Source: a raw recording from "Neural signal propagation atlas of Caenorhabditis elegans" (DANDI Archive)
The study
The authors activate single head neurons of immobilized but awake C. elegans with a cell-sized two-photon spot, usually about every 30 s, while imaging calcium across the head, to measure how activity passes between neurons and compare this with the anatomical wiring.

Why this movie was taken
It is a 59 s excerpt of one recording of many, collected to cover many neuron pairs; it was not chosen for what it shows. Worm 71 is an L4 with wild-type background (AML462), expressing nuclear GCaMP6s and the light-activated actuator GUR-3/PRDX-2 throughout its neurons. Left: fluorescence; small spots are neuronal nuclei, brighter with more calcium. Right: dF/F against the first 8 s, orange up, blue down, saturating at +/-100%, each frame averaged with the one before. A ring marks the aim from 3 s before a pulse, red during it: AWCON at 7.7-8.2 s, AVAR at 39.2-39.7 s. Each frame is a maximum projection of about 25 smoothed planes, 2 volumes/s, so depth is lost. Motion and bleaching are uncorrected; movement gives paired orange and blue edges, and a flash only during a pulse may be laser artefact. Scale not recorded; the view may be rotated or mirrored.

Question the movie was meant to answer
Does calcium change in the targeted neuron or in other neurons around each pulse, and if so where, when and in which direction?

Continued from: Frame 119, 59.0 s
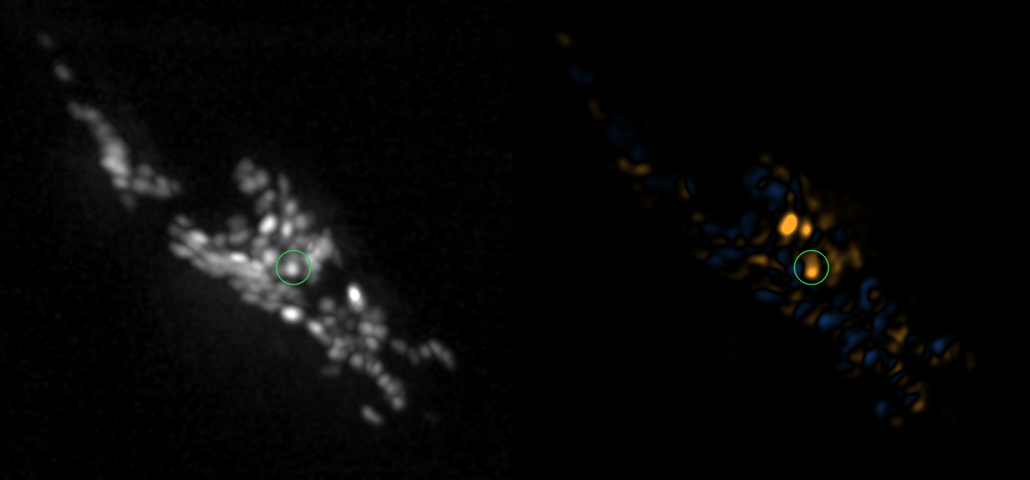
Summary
Head neurons signal through synapses, gap junctions and neuropeptides. Nuclear GCaMP6s reports their calcium late and smoothed, and GUR-3/PRDX-2 lets light depolarize a chosen cell. Before stimulation a few nuclei drifted weakly upward, while the nuclei at the edge of the main mass flipped briefly and repeatedly, probably pushed by muscle. AWCON's pulse (7.7-8.2 s) gave only a one-volume flash at the aim's centre. At the aim's edge, one cell rose from about 9.5 s, peaked at 14 s and mostly decayed by 19-21 s. Another began at about 13 s, climbed steeply to 16 s and stayed saturated in dF/F to 59.0 s, suggesting maintained calcium entry. Two nuclei farther along held fluctuating moderate gains, the first already rising before the pulse; these weakened by 46 s and are no longer evident at 59.0 s. AVAR's site stepped up at 36.0 s during a tissue shift, and its pulse (39.2-39.7 s) brought no prompt rise. The plateau cell's neighbour began to gain at about 41-43 s, stepped up near 50 s and stayed high. AVAR's site fluctuated, with equal peaks near 52 and 59 s.

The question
The movie answers partly. Calcium clearly rises in other neurons or sites, but neither aim's centre shows a prompt gain that clearly outlasts its pulse. After AWCON, two sites beside the aim increase from about 9.5 and 13 s. The first has the delay and slow climb of a directly stimulated cell, as ADLR shows in another recording of this dataset, so it could be AWCON itself if the aim was off. After AVAR, the plateau cell's neighbour increases within about 2-4 s, soon enough to be downstream, but AVAR's own site does not change clearly. Weak losses do not establish inhibition. With one trial per target and no unstimulated control, evoked and spontaneous activity cannot be separated.

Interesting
1. The plateau neuron stays raised for about 45 s, starting 5 s after a half-second pulse. This could be an intrinsic plateau potential, recurrent drive or lingering GUR-3/PRDX-2 signalling. I am confident in the persistence, not the cause. Tests: identify the cell, repeat with sham pulses and without the actuator, and record its voltage.

2. Its neighbour joins almost 30 s later, a few seconds after AVAR's pulse. AVAR may have recruited it, the pair could be coupled partners, or they may share a slow neuropeptide or brain-state input; chance is equally possible. The rise is fairly secure, the link weak. Tests: repeat AVAR pulses and stimulate the plateau cell directly, correlate the pair across recordings, and compare *unc-31* mutants, which impair dense-core vesicle release, and gap-junction mutants.

3. AVAR's site is raised before its pulse. AVA may already have been in a high, reversal-like state, limiting a further response. Confidence is low, because the gain appeared in a single step as the tissue shifted. Tests: motion-correct with a calcium-insensitive red nuclear marker, and compare pulses given in low and high AVA states.

